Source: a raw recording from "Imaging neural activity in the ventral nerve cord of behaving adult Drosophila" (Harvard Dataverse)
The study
The authors open the dorsal thorax of adult flies to image neurons of the ventral nerve cord and neck connective by two-photon microscopy while the tethered fly moves its legs on an air-supported ball.

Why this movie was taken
It is one whole, unselected trial from a collection made to assess what DNa01 descending neurons (line SS00731), a left-right pair, do during behaviour; it may be uneventful. Left: x-z cross-section of the neck connective; vertical is depth (scale unknown, spots elongated by the optics), 0.166 µm/px horizontally. Cyan is GCaMP6s (calcium), red is tdTomato (activity-independent), white is both. Cyan rising relative to red reports calcium; shifts or changes shared by both suggest tissue motion, which is uncorrected. Spots are not individually identified, may include other axons, and the fly's left/right is unrecorded. Right: infrared side view; yellow is a computed tint on pixels that moved during that frame; black means no video (it covers 1.3-233.5 s). 350 frames, 0.669 s apart, 0-233.5 s, each neural image a smoothed mean of 2 scans. One snapshot per frame, so steps and walking direction are not resolved. Air puffs at 87.4, 139.4 and 171.3 s; behaviour is otherwise spontaneous. No control group.

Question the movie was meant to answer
Does calcium in the labelled axons change over the trial, in which spots, and is there any relation to the fly's movements or the air puffs?

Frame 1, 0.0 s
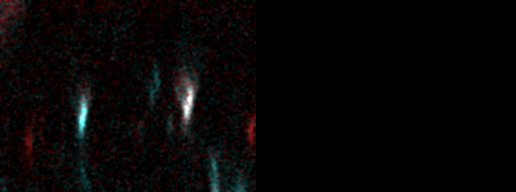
DNa01 neurons are a left-right pair of descending neurons. Their cell bodies and dendrites lie in the brain, and each sends an axon through the neck connective into the ventral nerve cord, where it can influence leg motor circuits. In other work, DNa01 firing predicts turning during walking [PMC12279373]. Spikes travelling down such an axon open voltage-gated calcium channels, and calcium binding brightens GCaMP6s over a fraction of a second, fading over one to a few seconds, so each frame reports a blurred sum of recent firing rather than single spikes. The trial asks whether this calcium follows spontaneous movement or the three air puffs.

The connective is cut across here, and two bright axon profiles about 18 µm apart are the likeliest DNa01 pair, though their identity is a guess. One is dominated by GCaMP6s over tdTomato, while the other carries both strongly. That difference could mean higher calcium in the first axon, but unequal expression of the two proteins would look the same, so one frame cannot establish activity. Fainter profiles, some mainly GCaMP6s and others mainly tdTomato, may be other axons or surrounding tissue; this line is known to label some ascending neurons too [PMC12279373]. The fly is not yet on video, so its behaviour is unknown; this frame serves only as a starting reference for each profile's ratio.

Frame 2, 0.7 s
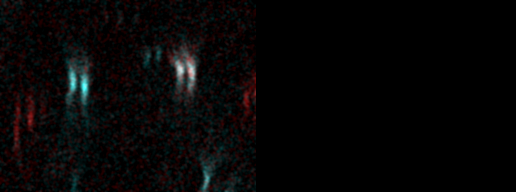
The neck connective is shifting as a whole, probably pulled by the fly's own body movement, such as leg, neck or gut muscle action. Both candidate DNa01 axons, the faint profile between them and the mainly tdTomato profile at the edge have all become doublets with nearly the same sideways separation, about 2 µm, and the set has also moved in depth. No axon has split: each frame averages two scans, so tissue that moved between them would be recorded at two positions. The activity-independent tdTomato doubles too, which fits motion rather than calcium.

Each half of a doublet carries only part of the signal, so the dimming of the second axon in both proteins is not evidence of reduced firing. The first axon stays dominated by GCaMP6s and the second still carries both, so no clear calcium change is seen in either. With no video yet, the movement behind the shift cannot be identified.

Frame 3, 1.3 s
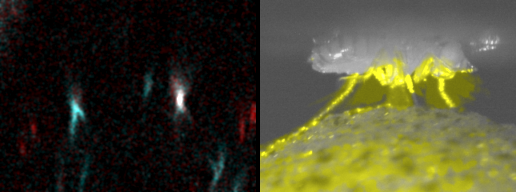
The fly is now visible and moving vigorously: several legs and much of the ball's surface are tinted as moving, which fits walking, though one snapshot cannot show steps or direction. This supports the earlier guess that body movement is pulling on the connective, although the first two frames had no video to confirm it.

The connective has moved again. Both candidate DNa01 axons, the faint profile between them and the mainly tdTomato profiles at the edges shift the same way in depth, and tissue carrying both proteins enters at a corner. The second axon's doublet has collapsed into one compact profile, brighter in both GCaMP6s and tdTomato, as expected if its two scans now overlap. The first axon looks forked and dimmer in GCaMP6s, but smearing by motion could explain that. With so little tdTomato there for comparison, a calcium fall cannot be claimed, and neither axon shows a clear rise linked to the leg movement.

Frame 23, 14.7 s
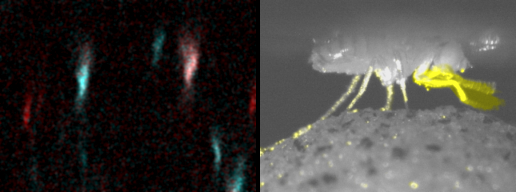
The fly has stopped walking: the ball is still and most legs are planted, while one end's legs, probably the forelegs, sweep off the ball in what may be grooming. With walking muscles quieter, the connective is probably pulled about less, and both candidate DNa01 axons have become single compact profiles after repeated doubling and bending during the walk. They also sit displaced in depth together, as they did during a brief lull in ball motion at about 6 s, suggesting that posture sets where the connective lies.

The second axon now has less GCaMP6s relative to tdTomato than at the start, whereas the first stays GCaMP6s-dominated. Motion should affect both proteins alike, so this hints at lower calcium in the second axon alone, perhaps from reduced firing. It does not simply track walking: the ratio dipped near 6 s, partly recovered by 10 s and was low again at 12.7 s, while the ball was still turning.

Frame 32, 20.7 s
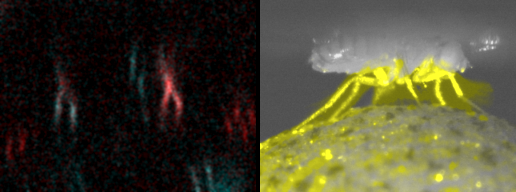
Calcium has probably fallen in both candidate DNa01 axons. The first, GCaMP6s-dominated until about 16 s, carries the two proteins nearly equally from 16.7 s, and the second drifts much further toward tdTomato, its ratio falling about threefold by 18.7 s. The earlier hint of a fall in the second axon alone therefore no longer holds. The faint profile between them stays mainly GCaMP6s, which argues against a general loss of that signal, and tdTomato in both axons is unchanged. Because the first axon's ratio changed, its initial GCaMP6s excess was not purely an expression difference. Reduced firing, with calcium then being cleared, is a plausible cause.

The decline spans the probable foreleg grooming, which ends with all visible legs planted by 18.7 s. Vigorous leg and ball movement resumes by 19.4 s. The second axon may be edging up by 20.7 s, but neither has clearly recovered, as expected so soon with a slow sensor. The connective shifts sideways by up to 5 µm and its profiles double again, as expected from body movement. It was also displaced in depth at 18.7 s, when the legs were still, so leg movement is not its only source of motion.

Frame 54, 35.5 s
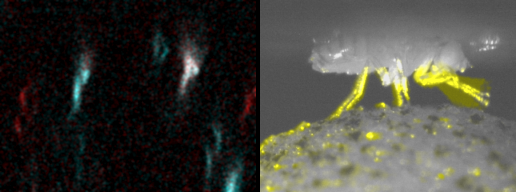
Calcium has probably risen again in both candidate DNa01 axons after walking resumed, most simply because they are firing more. The first axon goes from nearly equal proteins back to GCaMP6s dominance by 23.4 s. The second moves most of the way back by 22.7 s, keeps a slight tdTomato lean, and reaches balance by about 26 s and a slight GCaMP6s excess around 28 to 31 s. The edge profiles stay mainly tdTomato, so a general gain in GCaMP6s signal is unlikely. At 30.8 s both axons double by about 4 µm yet keep high ratios, so motion alone does not explain the rise.

Legs and ball keep moving vigorously until at least 34.8 s. By 35.5 s the ball has nearly stopped and the forelegs are lifted, perhaps to groom. The second axon is then edging back toward tdTomato while the first stays GCaMP6s-rich. A rise spread over several seconds could mean firing that builds up, but similar work models GCaMP6s as decaying over about 3 s [PMC9605690], so the sensor's own summing of steady firing would look much the same. The second axon's ratio also fell during the earlier walk, so walking is not its only influence.

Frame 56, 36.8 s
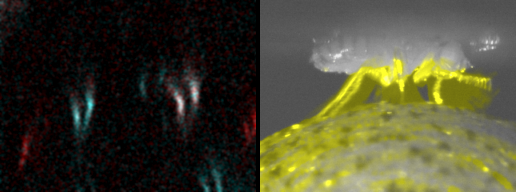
The fly has resumed vigorous movement after a pause of about a second: the ball is turning again by 36.1 s, and by 36.8 s fore-, mid- and hindlegs all sweep widely, which fits renewed walking. The foreleg lift at 35.5 s may therefore have been part of a brief interruption rather than a grooming bout, though snapshots cannot settle it.

The restart probably tugs on the connective. Both candidate DNa01 axons were compact at 36.1 s, but both are doubled by about 2 µm at 36.8 s, and the edge profiles shift with them in depth. Splitting the signal between two positions explains why each half is dimmer.

Neither axon shows a calcium rise at the restart. The first stays GCaMP6s-dominated, and the second remains near balance, leaning slightly toward tdTomato. Firing may thus be little changed, but GCaMP6s lag and only about one second of movement leave a delayed rise possible, like the slow recovery after 20 s.

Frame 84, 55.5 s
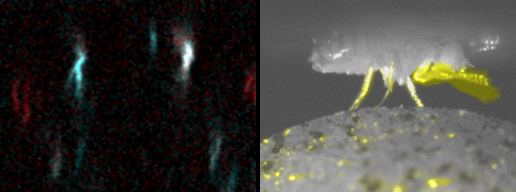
The two candidate DNa01 axons probably diverge in calcium. The second is near balance from 38 to 41 s, dips briefly toward tdTomato around 42 s while the fly is moving vigorously, and then climbs to a slight GCaMP6s excess by 54 to 55.5 s. The first does the opposite for a while: its GCaMP6s excess shrinks from about 46 s, is nearly gone by 48 s and returns by 51.5 s. Motion should affect both alike, so their firing is probably not locked together, as might be expected if turning drives them unequally; turning cannot be checked here. The brightest part of the second axon may be saturated, making its ratio less certain.

The first axon's dip coincides with a slowing of the ball from about 44 to 48 s and ends as vigorous movement returns by 49.5 s, so it could reflect the lull. The second axon ignores that same lull. A 7 µm sideways jolt of the connective near 48 s comes after the first axon's fall has begun, so it does not explain it.

By 55.5 s the forelegs sweep off the ball, possibly grooming, and the connective is displaced in depth, as at 40.1 s. At 46.2 s, with hindlegs moving instead, the displacement is smaller, so foreleg posture may contribute to it.

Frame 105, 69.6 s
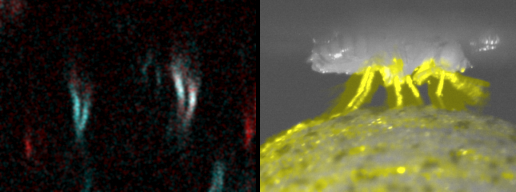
Calcium has probably fallen and recovered in both candidate DNa01 axons, in the clearest link to walking so far. While the ball is still and the forelegs sweep and then settle, GCaMP6s drains from both axons. By 62.9 s every visible leg is planted, the second axon is mainly tdTomato, and even the first leans that way. The ratio already falls during the foreleg sweeps, so these sweeps do not sustain the earlier level, although calcium left from walking may simply be clearing.

Walking-like movement is back by 64.9 s, when both ratios are still low. Both axons are near balance by 66.9 s, and by 69.6 s the first is again GCaMP6s-dominated, with the second balanced or slightly above. The faint profile between them stays mainly GCaMP6s and the edge profiles mainly tdTomato, so motion or a general signal change is an unlikely cause.

The simplest reading is that firing drops at rest and resumes with walking, the lag reflecting slow GCaMP6s or gradual recruitment. The stop near 15 to 19 s showed the same fall; the other, shorter lulls may have been too brief. Whether firing drives walking or accompanies it remains open.

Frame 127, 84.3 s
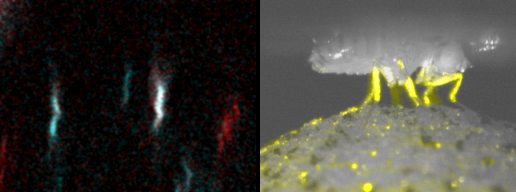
Calcium in the second candidate DNa01 axon has probably dipped and recovered while the fly kept moving. Its signal is near balance at 72.3 s, leans clearly toward tdTomato at 74.3 s and returns to balance or a slight GCaMP6s excess by 81.6 to 84.3 s. The first axon stays GCaMP6s-dominated through that dip, which argues against motion or a general signal loss. By 84.3 s its upper part is closer to balance, perhaps the start of a small fall, though one frame cannot settle it.

The dip coincides with widespread ball and leg movement, so the fall-at-rest, rise-with-walking reading is incomplete, at least for the second axon. Unequal drive during turning could explain it, but turning cannot be checked here.

Body movement still displaces the connective: both axons double by about 4.5 µm at 79.6 s, yet the second's ratio is already recovering. At 84.3 s the ball has slowed while the legs still move, before the first air puff.

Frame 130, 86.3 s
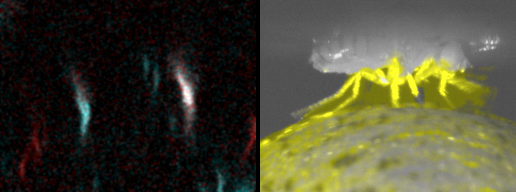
The fly is moving vigorously again as the air puff approaches: at 84.3 s the ball was slow, but by 86.3 s several legs are widely splayed or sweeping and the ball surface is streaked by motion, which fits renewed walking. All of this precedes the puff at 87.4 s, so the puff cannot have caused it.

Body movement probably drags the connective about 5 µm sideways, in two steps. Both candidate DNa01 axons, the faint profile between them and the mainly tdTomato edge profiles shift together.

Calcium may have slipped slightly in both axons. The second goes from a slight GCaMP6s excess to a slight tdTomato lean from 85.0 s, with saturation of its brightest part adding doubt. The first stays GCaMP6s-dominated, but its excess over tdTomato is about a quarter smaller from 84.3 through 86.3 s than over the preceding seconds, which supports the small fall suggested at 84.3 s. The brief slowing of the ball is a possible reason; the connective's displacement is another, though the ratios stay lower once it is back in place. Neither axon shows a calcium rise with this burst, and GCaMP6s lag leaves a later one possible.

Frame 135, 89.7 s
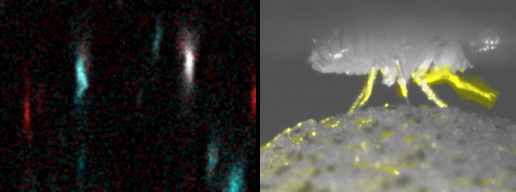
The first air puff, at 87.4 s, evokes no clear calcium response in either candidate DNa01 axon. In the 2.3 s that follow, the first axon stays GCaMP6s-dominated and the second stays near balance, with only small flickers toward tdTomato. GCaMP6s should have reported a strong burst of firing by now, but a modest change could be hidden by saturation in the second axon, or build as slowly as earlier recoveries did. The burst of movement under way at 86.3 s has not produced a delayed rise either.

The fly was already moving vigorously before the puff and keeps moving just after it. Ball motion then dwindles, and by 89.7 s the ball is nearly still while a foreleg sweeps off it. The puff may have prompted this stop, but similar pauses came without one. The labelled profiles move together in depth at the stop, and GCaMP6s-rich tissue enters the section, again fitting a posture-dependent shift of the connective rather than newly active axons.

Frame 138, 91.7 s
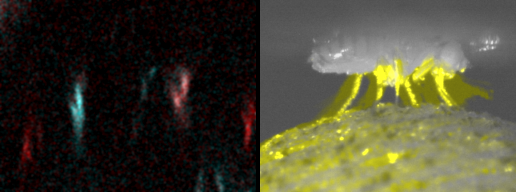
Calcium has probably fallen in the second candidate DNa01 axon during the pause, which fits reduced firing as the fly stops walking. Its signal slides from balance at 89.7 s to a clear tdTomato lean by 91.0 s, when the profile is compact, so doubling cannot explain the change. The first axon stays GCaMP6s-dominated, which argues against a general signal loss. The fall comes 3 to 4 s after the puff, during a pause like earlier ones that came without a puff, so a delayed inhibitory effect is possible but not needed.

The ball is still while the foreleg sweeps and then lowers. By 91.7 s all visible legs and the ball move vigorously, probably renewed walking, yet the second axon still leans toward tdTomato; sensor lag could hide a rise this early.

The connective starts returning in depth at 91.0 s, as the foreleg comes down and before the ball turns, supporting a role for foreleg posture. The GCaMP6s-rich tissue slides out with it, so its loss is motion.

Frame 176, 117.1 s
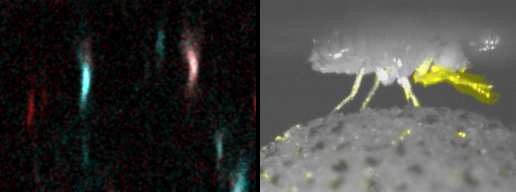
Calcium in the second candidate DNa01 axon has probably fallen further in a renewed pause, risen during sustained walking and started to fall as walking ends, repeating the pattern seen around 62 to 70 s. The movement at 91.7 s is only a brief burst: from 92.3 to 94.3 s the ball is still again while the forelegs sweep, perhaps grooming, and the axon becomes strongly tdTomato-rich. The first axon keeps its full GCaMP6s excess throughout, the clearest sign yet that the two axons are not locked together, since this pause drained only one.

Legs and ball move again from 95.0 s. The second axon stays tdTomato-rich until about 98 s, nears balance by 99 to 100.4 s and is balanced or slightly above at 104.4 and 108.4 s, a delay that slow GCaMP6s or firing that builds up could both produce. Saturation there may hide the peak. The lean toward tdTomato at 113.1 s, with the ball slowing, is slight and brief.

By 117.1 s the ball is still, the other legs are planted and the forelegs sweep; the axon leans clearly toward tdTomato in a compact profile, so doubling is not the cause. The rise comes over 10 s after the puff, making walking the likelier correlate. The depth shift and the GCaMP6s-rich tissue return with each foreleg lift, as before.

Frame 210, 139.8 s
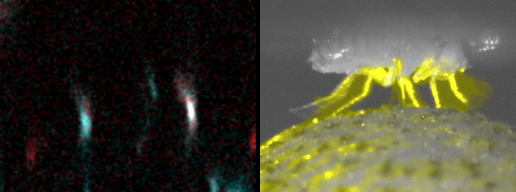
Calcium has probably fallen and recovered in both candidate DNa01 axons, most simply because firing drops while the fly stands still and resumes with walking. This is the longest rest so far and strengthens that link. By 121.1 s the forelegs are down and the fly is motionless, and the second axon is already mainly tdTomato. The first loses GCaMP6s more slowly, nearing balance by 128.5 s. It is still there at 132.5 s, when only small leg shifts occur and the connective moves enough to double the profiles.

With vigorous leg and ball movement at 135.8 s, the first axon is GCaMP6s-dominated again while the second has only begun to recover, reaching balance by 139.8 s. The second thus falls earlier and recovers later here, whether from different firing or different GCaMP6s levels. The faint profile between them and the edge profiles keep their ratios, arguing against motion. Walking and both recoveries begin before the second puff at 139.4 s, and 0.4 s is too soon to judge a response.

The connective also lurches in depth about every 2 to 3 s from 120 to 130 s, bringing a profile that carries both proteins into the section and out again, although the legs are planted. Slight movements near the mouthparts or the abdomen tip accompany some lurches, so proboscis or gut muscles are a likely source.

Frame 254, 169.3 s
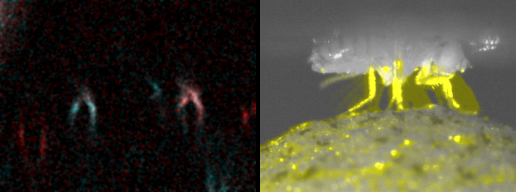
Calcium has probably fallen in both candidate DNa01 axons around a stop and started to recover with movement, again most simply through lower, then renewed firing. After the second puff, neither axon shows a clear rise beyond the recovery already under way: at 144.5 s the first is GCaMP6s-dominated and the second near balance. A brief or saturated response could be missed. The second axon flickers toward tdTomato between 146 and 150 s amid vigorous movement, so rest is not its only influence.

The main fall begins around 152 s, as the ball slows and the hindlegs lift off and sweep together, probably grooming, until about 156 s. Both axons drain during this bout, the first slightly sooner, so vigorous hindleg use does not sustain their calcium. By 159.2 s the fly is motionless, the second axon is mainly tdTomato and even the first leans that way, while the faint profile between them stays GCaMP6s-rich.

Movement returns from about 162.6 s. The first axon has partly recovered by 164.6 s, but the second has not. Another hindleg sweep interrupts walking near 166 s. By 169.3 s the second is regaining GCaMP6s. Both axons and an edge profile are doubled then, as body movement would cause. This recovery precedes the third puff.

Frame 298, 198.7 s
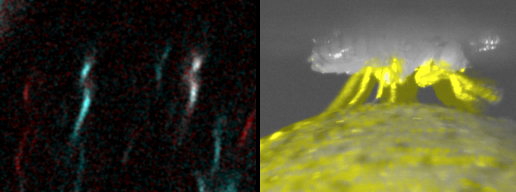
Calcium in the second candidate DNa01 axon has probably risen, dipped twice and risen again, once around a short stop and once within continuous movement. After the third puff at 171.3 s the axon climbs from a clear tdTomato lean to balance by 175.3 s. It had been flat for the preceding 2 s, during a lull in movement, and leg and ball movement picks up at the same time as the rise. A puff effect therefore cannot be ruled out, but renewed walking is enough to explain it, as in earlier recoveries.

From 186.0 to 187.3 s the ball is still and the forelegs sweep, and the axon falls to about half balance, then partly recovers by 191 s. It dips again from 193 to 196.7 s while legs and ball move as vigorously as at any time, and is balanced by 198.7 s. Walking vigour alone therefore does not set its firing; turning could, but cannot be checked. The first axon becomes strongly GCaMP6s-dominated by 175.9 s and stays so, apart from a slight loss at the stop, which argues against motion or general signal loss.

Both axons shift in depth together at 184.0, 186 to 187 and 198.7 s, with forelegs off the ball, fitting the earlier posture link.

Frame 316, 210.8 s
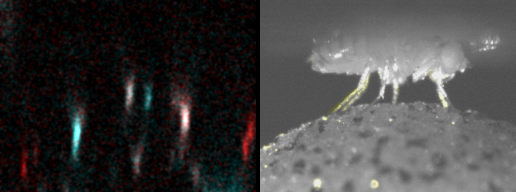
Calcium in the second candidate DNa01 axon has probably fallen as walking broke up, consistent with reduced firing. It stays near balance through 202.7 s, when the ball is already slowing, and leans toward tdTomato by 204.7 s, with the ball still and the forelegs sweeping. The first axon loses part of its GCaMP6s excess then too, but regains it by 208.7 s. Vigorous ball and leg movement from 205.4 s brings the second axon back near balance by 206.7 s, within about 2 s. After so short a stop it had fallen only a little, so a quick return does not contradict the slower recoveries after long rests. The forelegs alone do not hold the ratio up, which supports a link with walking rather than leg movement in general, though turning remains untested.

By 210.8 s the fly stands almost still. The second axon leans toward tdTomato again while the first remains GCaMP6s-dominated. A profile carrying both proteins appears beside the faint one between them; because its tdTomato appears too, it has probably moved into the section rather than become active.

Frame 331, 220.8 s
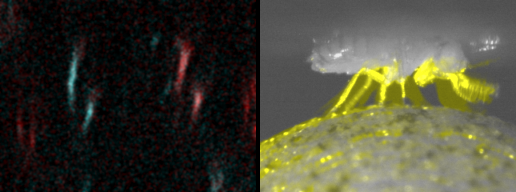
Calcium has probably drained from both candidate DNa01 axons during rest and begun to return with walking, again most simply because firing falls and resumes. With the legs planted and the ball still, the second axon slides from a slight tdTomato lean to mainly tdTomato by 215.4 s and keeps falling until 218.8 s. The first falls over the same seconds but less far, nearing balance by 217.4 to 218.8 s. The faint profile between them stays GCaMP6s-rich, arguing against general signal loss. No leg moves through most of this rest, yet the decline is about as fast as in pauses with foreleg sweeps.

Vigorous walking-like movement is back at 219.4 s. The first axon is already turning up then, while the second is still at its lowest. By 220.8 s the first is GCaMP6s-dominated and the second less tdTomato-rich, repeating the order seen after the last two long stops. No puff occurs here, so this cycle is spontaneous.

Both axons are doubled by about 2.5 to 3 µm at 220.8 s, as walking would cause. They also double at 214.1 s with the legs still, when slight movement near the mouthparts may have tugged the connective. The profile carrying both proteins has gone, supporting its passage through the section.

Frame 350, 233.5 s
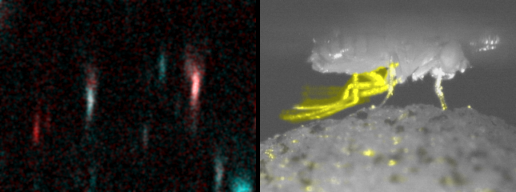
Calcium in both candidate DNa01 axons has probably risen with sustained walking and fallen again as walking broke up, most simply because firing built up and then dropped. The second axon goes from a tdTomato lean at 220.8 s to balance by 224.8 to 227.5 s, even while doubled by movement. The first reaches its usual GCaMP6s excess sooner, by 222.8 s, then loses part of it from 226 s while the fly is still walking, another sign that the pair is not locked together.

The second stays balanced at 229.5 s, when the ball has just stopped and the forelegs sweep, perhaps because GCaMP6s is slow to decay; saturation there blurs the ratio. It leans toward tdTomato by 230.1 s, and the first nears balance by 230.8 s. The leg and ball movement at 231.5 s is a burst too short to reverse this. Both ratios are low at 233.5 s, when the ball is still and the hindlegs sweep, probably grooming. The faint profile between them stays GCaMP6s-rich. Calcium thus follows walking with a lag of seconds and is not held up by these leg sweeps, and no puff is involved.

The GCaMP6s-rich corner tissue remains in the section with the forelegs down, so foreleg lifting is not required for that shift.

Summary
DNa01 descending neurons carry signals from the brain through the neck connective to leg circuits in the ventral nerve cord. Firing admits calcium, which GCaMP6s reports against tdTomato. The two brightest profiles, about 18 µm apart, are probably the DNa01 pair, though unconfirmed.

The fly alternated vigorous walking-like bouts with rests and probable grooming. Calcium probably fell in both axons around the stops near 15-19, 56-64, 117-133, 152-162 and 210-219 s, and recovered over seconds as walking resumed. In the second axon the GCaMP6s-to-tdTomato ratio fell three- to fivefold, from about 1 to 0.2-0.3; in the first it fell from above 2 to about 0.5-1.1. In a shorter pause at 92-94 s only the second axon fell. It also dipped during continued movement (about 74 and 193-197 s) while the first stayed GCaMP6s-rich. Body movement repeatedly shifted and doubled all the profiles, but tdTomato and the faint middle profile's ratio did not follow walking, so motion does not explain these changes.

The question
Largely answered for movement. The ratio changes in both candidate axons, most in the second, and it follows movement averaged over the preceding few seconds: closely in the second axon (correlation 0.92 with leg movement smoothed over 3 s) and less closely in the first (0.74). An earlier trial of this fly and a trial of another fly show the same relation in their two brightest profiles. Other recordings also find DNa01 hyperpolarized when the fly stops [PMC12279373]. No puff evoked a response that stands apart from walking: the fly was already moving at the first, and the recovery was well under way before the second. After the third, at 171.3 s, the second axon rose over 4 s, but walking picked up at the same time. Three puffs, possible saturation, unknown turning and uncertain spot identity prevent a firm answer on puffs, and correlation cannot show whether DNa01 drives walking or accompanies it.

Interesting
1. The two axons are not locked together. The second drains alone at 89-95 s, and recovers 3 to 5 s later than the first after the long stops ending near 133, 162 and 219 s. The order is not fixed: both fall together near 15, 57 and 212 s, the first falls slightly sooner near 154 s, and the second recovers first near 65 s. Unequal drive, as turning might require, fits a changing order better than a fixed difference in GCaMP6s level. Confidence is good for the differences, low for the cause. Record ball rotation and compare left and right turns.

2. Recovery takes several seconds after walking resumes. Similar work models GCaMP6s as decaying over about 3 s [PMC9605690], which matches the smoothing that fits best here, so sensor kinetics may explain most of the lag. Late recoveries in the second axon alone, as at 95-99 s, go beyond this and may reflect firing that builds up. Confidence is moderate. Test with faster sensors or electrophysiology, and by activating or silencing DNa01.

3. Foreleg or hindleg sweeps on a still ball do not keep calcium up (56-60, 92-94, 117, 152-156 and 233.5 s); it drains about as fast as with all legs planted (210-219 s). These axons may relate to locomotion rather than leg use in general, but sweeps also involve fewer legs. Confidence is moderate. Compare scored grooming bouts with rests of equal length and similar preceding walking.

